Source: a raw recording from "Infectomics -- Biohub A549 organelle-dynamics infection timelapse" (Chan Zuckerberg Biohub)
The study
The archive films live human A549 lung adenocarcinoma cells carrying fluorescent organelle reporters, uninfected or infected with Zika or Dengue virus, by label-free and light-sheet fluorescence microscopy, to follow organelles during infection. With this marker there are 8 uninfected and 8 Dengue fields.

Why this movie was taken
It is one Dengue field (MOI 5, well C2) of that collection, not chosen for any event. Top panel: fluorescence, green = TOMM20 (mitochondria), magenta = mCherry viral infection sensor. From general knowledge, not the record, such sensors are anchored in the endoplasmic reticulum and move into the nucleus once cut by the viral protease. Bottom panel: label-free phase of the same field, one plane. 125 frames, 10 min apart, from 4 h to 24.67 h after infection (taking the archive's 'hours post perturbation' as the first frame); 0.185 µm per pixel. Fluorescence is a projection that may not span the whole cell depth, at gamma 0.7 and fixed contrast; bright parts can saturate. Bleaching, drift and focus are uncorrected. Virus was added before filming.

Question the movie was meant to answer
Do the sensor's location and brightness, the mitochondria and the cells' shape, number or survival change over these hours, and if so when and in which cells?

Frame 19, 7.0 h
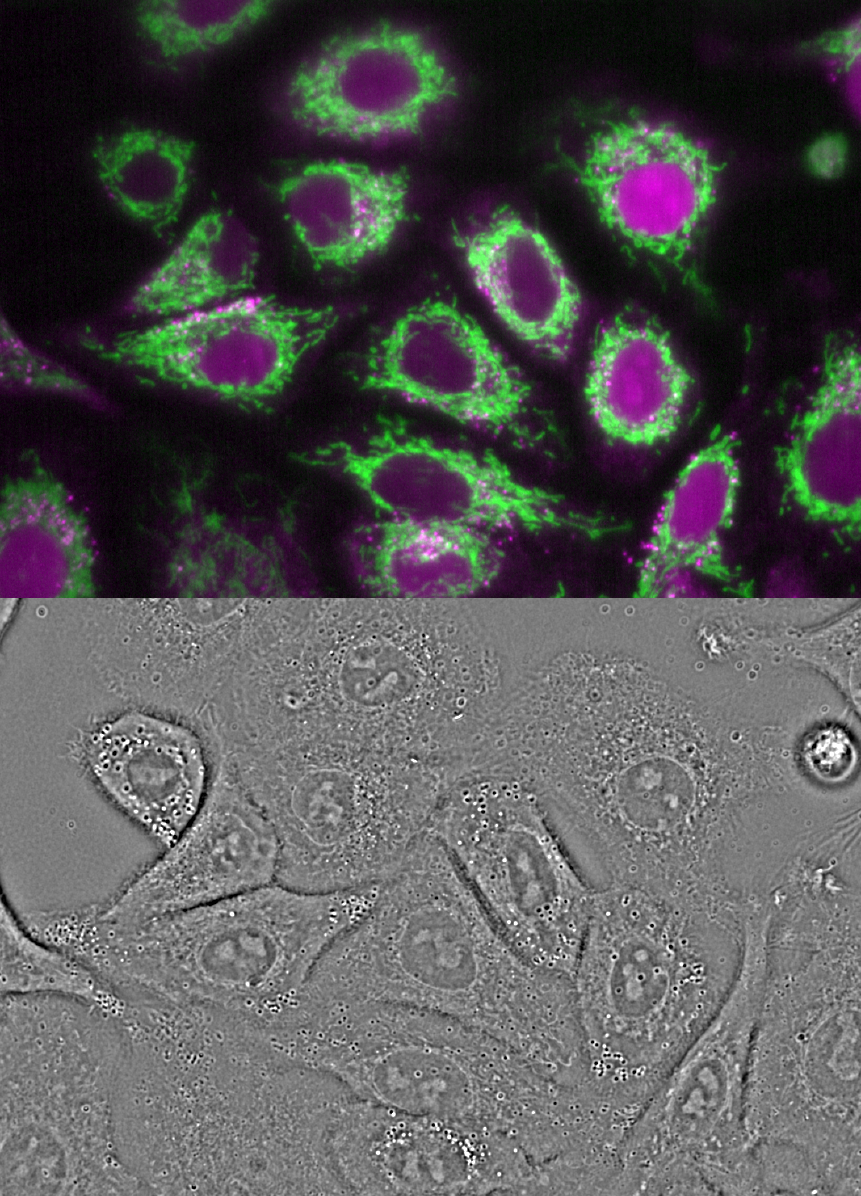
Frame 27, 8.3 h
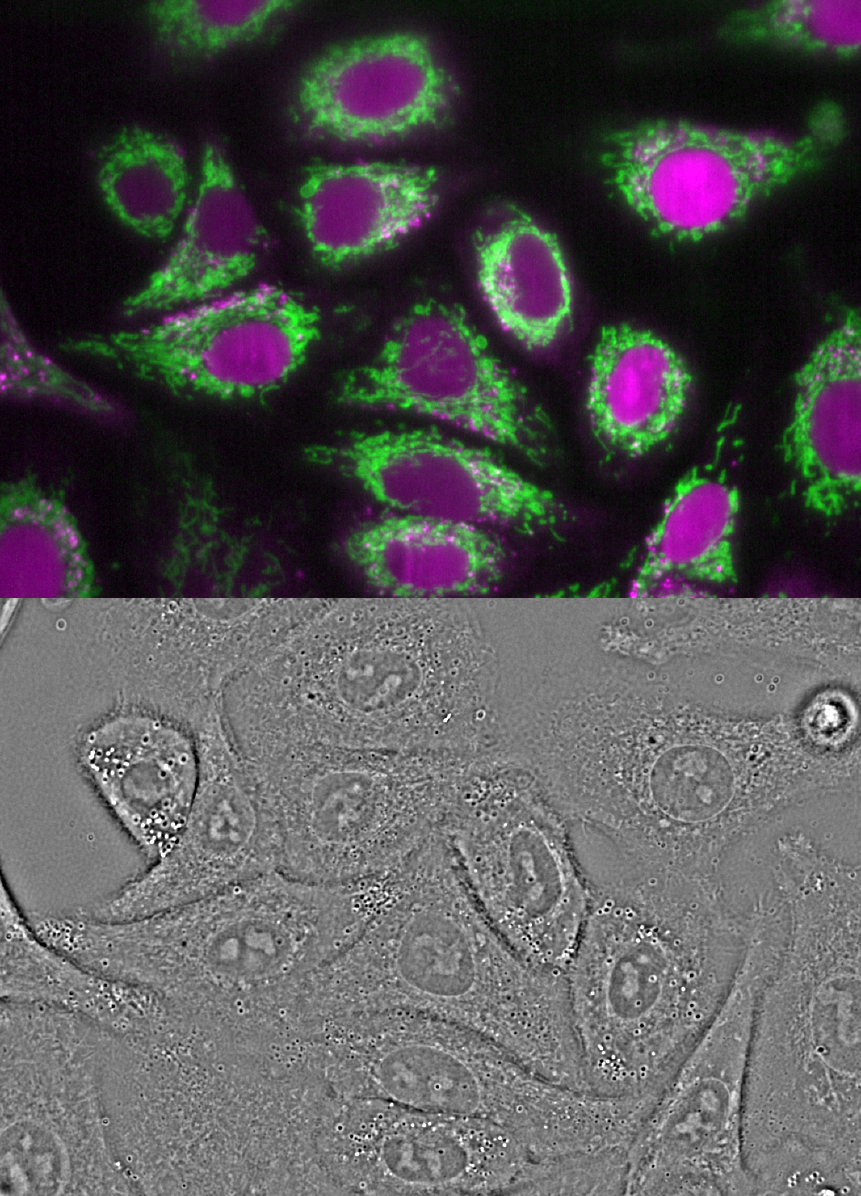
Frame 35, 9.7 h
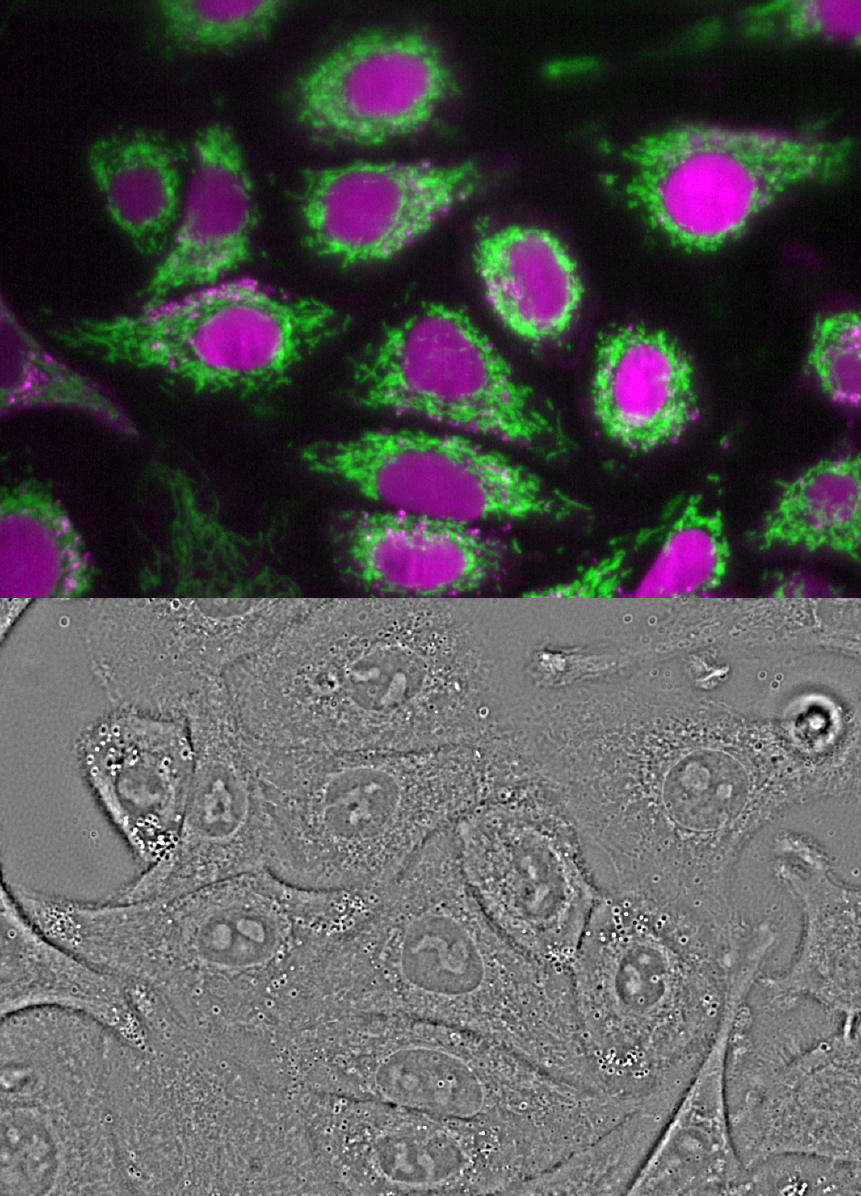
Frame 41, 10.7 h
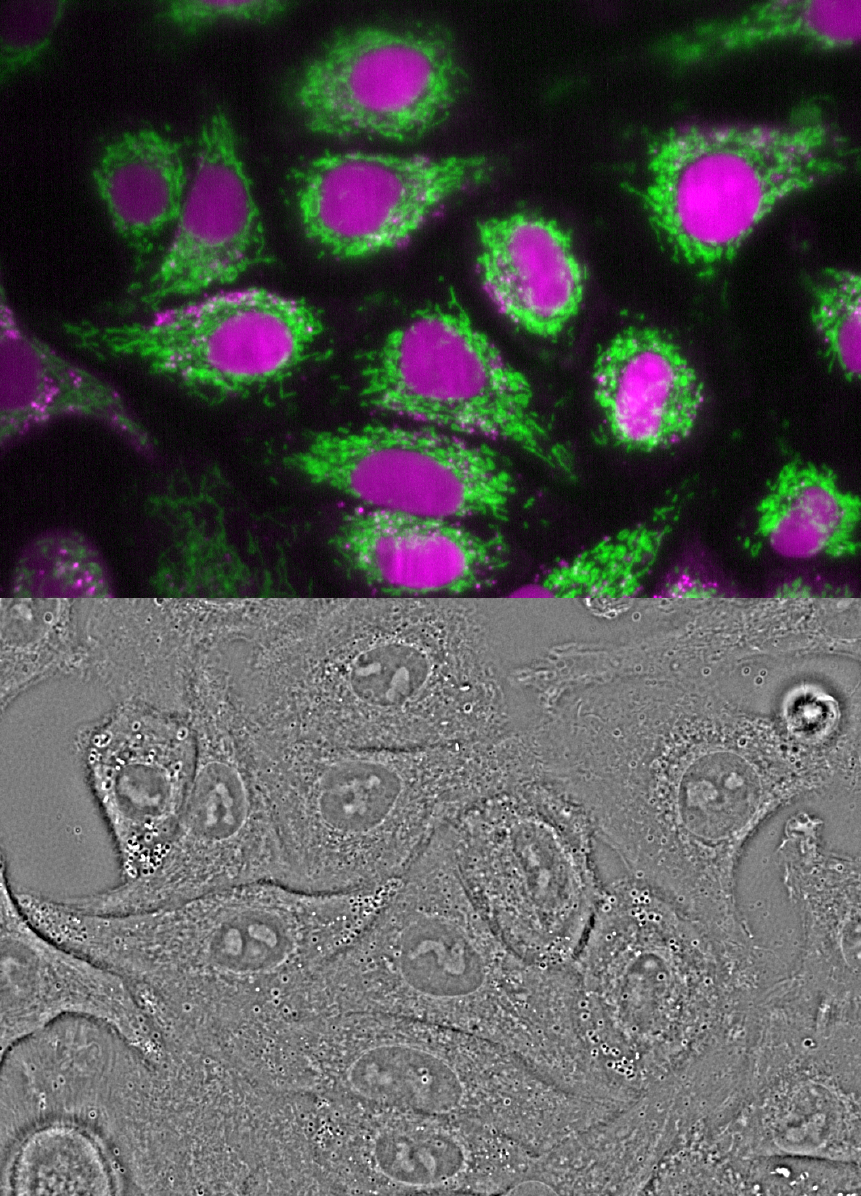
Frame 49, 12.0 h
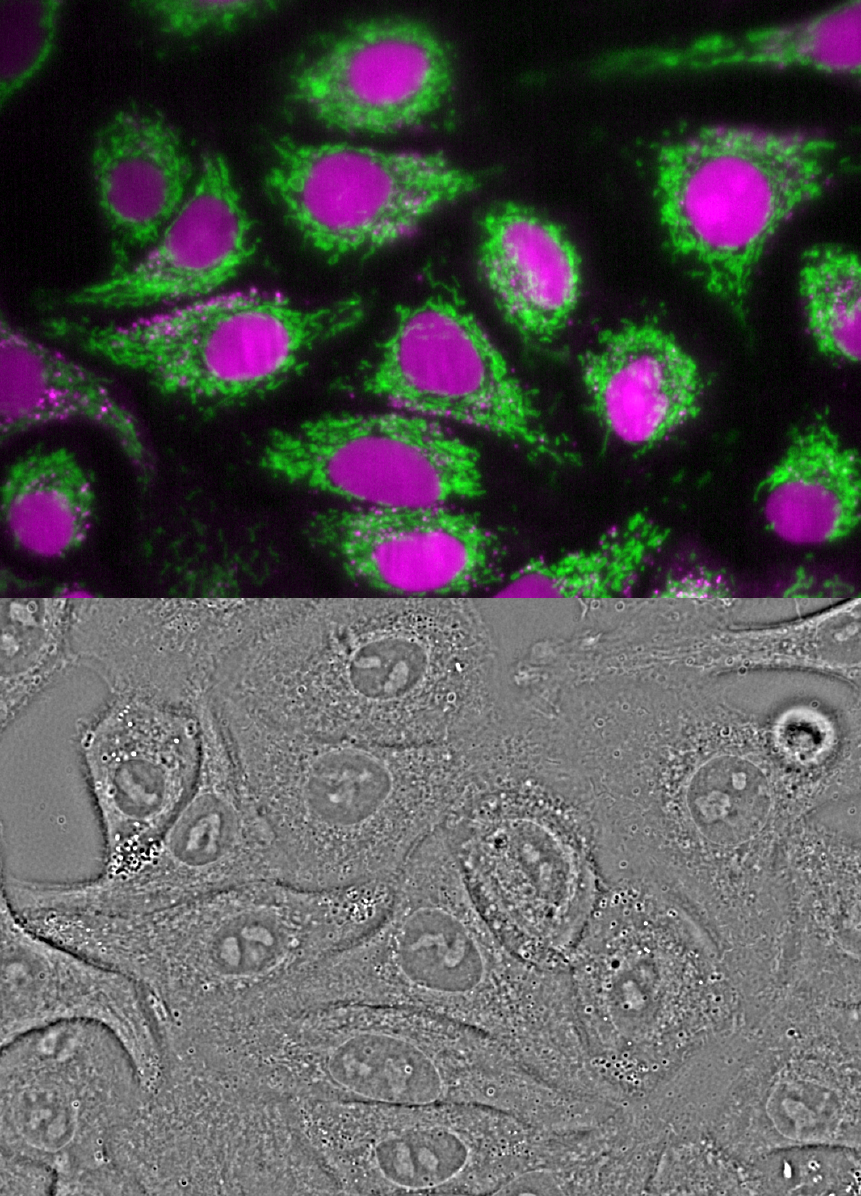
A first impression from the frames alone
A line of sensor persists along one cell margin long after that cell's nucleus has filled. Frames: from about 6.8 h the spindle-shaped cell carries a narrow sensor-rich band along the edge facing the newly born slender daughter. Little TOMM20 lies in the band. It is still recognisable at 12-17 h, although the same cell's nucleus is strongly mCherry-positive. No other cell shows such a long-lived linear pool, and this cell also keeps conspicuous cytoplasmic sensor at 22-24.7 h. Inference: this may be a peripheral ER domain whose sensor the viral protease does not reach, a lysosomal or folded-membrane pool, or ER packed at a cell-cell overlap. If the first, cleavage would be spatially uneven within one cell.

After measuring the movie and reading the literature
Sensor line is a row of ordinary puncta
The bright line along one infected cell's edge is a shifting row of small sensor-filled dots that were there before the sensor was cut, and uninfected cells have similar dots and, in one pair, similar rows, so this movie gives no evidence for a cell region that the viral protease cannot reach.

What cannot be tested comes first: there is no lysosome or ER marker, no z-stack and no bleaching, so the organelle is inferred, and the margin row itself is one cell in one movie.

The structure is real. In the spindle-shaped cell a red band some 19 µm long lies just inside the margin facing a newly born neighbour while the cell's nucleus fills with mCherry. Enlarged, it is a string of dots, with 10-12 peaks along it. The dots do not arise at 6.8 h: at 4 h the cell has a crescent of them around the same side of its nucleus, which condenses into a row near frame 14. When the neighbour rounds up to divide, the dots stay with the spindle cell. The bead pattern is hardly preserved even over 10 min. From about frame 82 the row breaks up and its dots gather beside the nucleus; the late cytoplasmic sensor is probably the same population.

Controls argue against a special domain. Both uninfected sensor fields opened contain such dots, and one pair of uninfected sisters shows facing rows along its border. The Dengue field without sensor has practically none, so the dots contain sensor mCherry. After nuclear filling, 21 of 26 cells at frame 60 and 23 of 30 at frame 100 in the three C2 fields still have at least ten dots. In the spindle cell the diffuse signal more than halves while the dots change little.

Two measurements go partly against this reading. The margin's share of the cell's dots rises from about 0.42 to 0.55 as the nucleus begins to fill, before returning to 0.42; I take this as gathering, but brief selective retention would look alike. The dots' field-wide area also rises during infection and not in uninfected fields, either because the background falls or because infection adds dots.

The most economical explanation is lysosomes or related vesicles holding mCherry, which is known to persist there (PMC3931630), temporarily lined up beneath a cell border. ER condensates or Golgi fragments remain possible. Uneven cleavage among ER subdomains has been reported with engineered reporters (PMC12336820), but this movie gives no evidence for it. Projection could flatten a sloping sheet of dots into a line; it cannot make the dots.

Only the duration, about 11 h in one cell, is unusual, and since my automatic row count failed I cannot say how rare it is. A lysosome dye in uninfected sensor cells would settle the identity. Users of this sensor should consider excluding puncta from nuclear-to-cytoplasmic ratios.

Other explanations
1. Peripheral ER domain not cleaved (first reader's first reading): about 5%. For: PMC12336820 reports that DENV protease does not efficiently cleave a tubule-localised reporter; margin share rises briefly. Against: beaded, present before cleavage, rearranging within 10 min, disperses, like puncta in uninfected cells.
2. ER condensates, folded ER or Golgi fragments, lined up: about 12%. For: no marker excludes them. Against: discrete round puncta, also in uninfected cells, no clear loss while the diffuse signal falls.
3. Overlap of two cells or a neighbour's thin edge in projection: about 2%. For: phase boundary runs beside the band; the file is a projection. Against: puncta stay with the spindle cell when the neighbour rounds up and after it dies.
4. Debris, autofluorescence or lipid droplets: about 1%. Against: practically absent without sensor; the dense phase granules sit at the cell's tips.
5. Image processing: saturation is negligible. Gamma was inverted for measurements. Projection cannot make discrete puncta, but could sharpen a sheet of puncta under a sloping edge into a line, and can blur neighbouring puncta into a continuous-looking band, as it did in the small overview.

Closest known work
Nearest: PMC3931630 (passages opened): mRFP/mCherry fluorescence persists in lysosomes, and cleaved tags remain there. Same: persistent red puncta. Differs: lysosomal fusion proteins; no viral sensor, no rows.
PMC12336820 (passages opened): DENV protease cleaves a sheet-localised but not efficiently a tubule-localised reporter; already a published form of uneven cleavage in one cell. Differs: engineered reporters; no marginal band in the passages read.
PMC9640912 (passages opened): ER-anchored reporter in DENV-infected U2OS, nuclear translocation from about 8 h. Same kind of sensor and timing. Differs: construct, cell line; the passages read mention no puncta.
PMC7923692 and PMC13703789 (abstracts only): peripheral lysosomes near focal adhesions; not infection, not cell-border rows.
PMC7744050 (abstract only): constitutive ER-phagy of excess ER membrane proteins in yeast; a possible origin of the puncta.
Left as new: only a long-lasting row of such puncta under a border, in one cell.

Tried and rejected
An automatic line detector over five movies fired everywhere, because thin ER rims beside nuclei also score; its counts are not used and no frequency of rows is claimed. The first quantification used nucleus positions wrong by up to about 20 px before frame 23 and gave a false abrupt fall of diffuse signal; corrected in a check. My first report said the margin share was flat at about one half; a tighter sector shows a brief rise, so that statement is withdrawn. Field-wide spot fractions depend on threshold, background and focus and are used for presence or absence only.

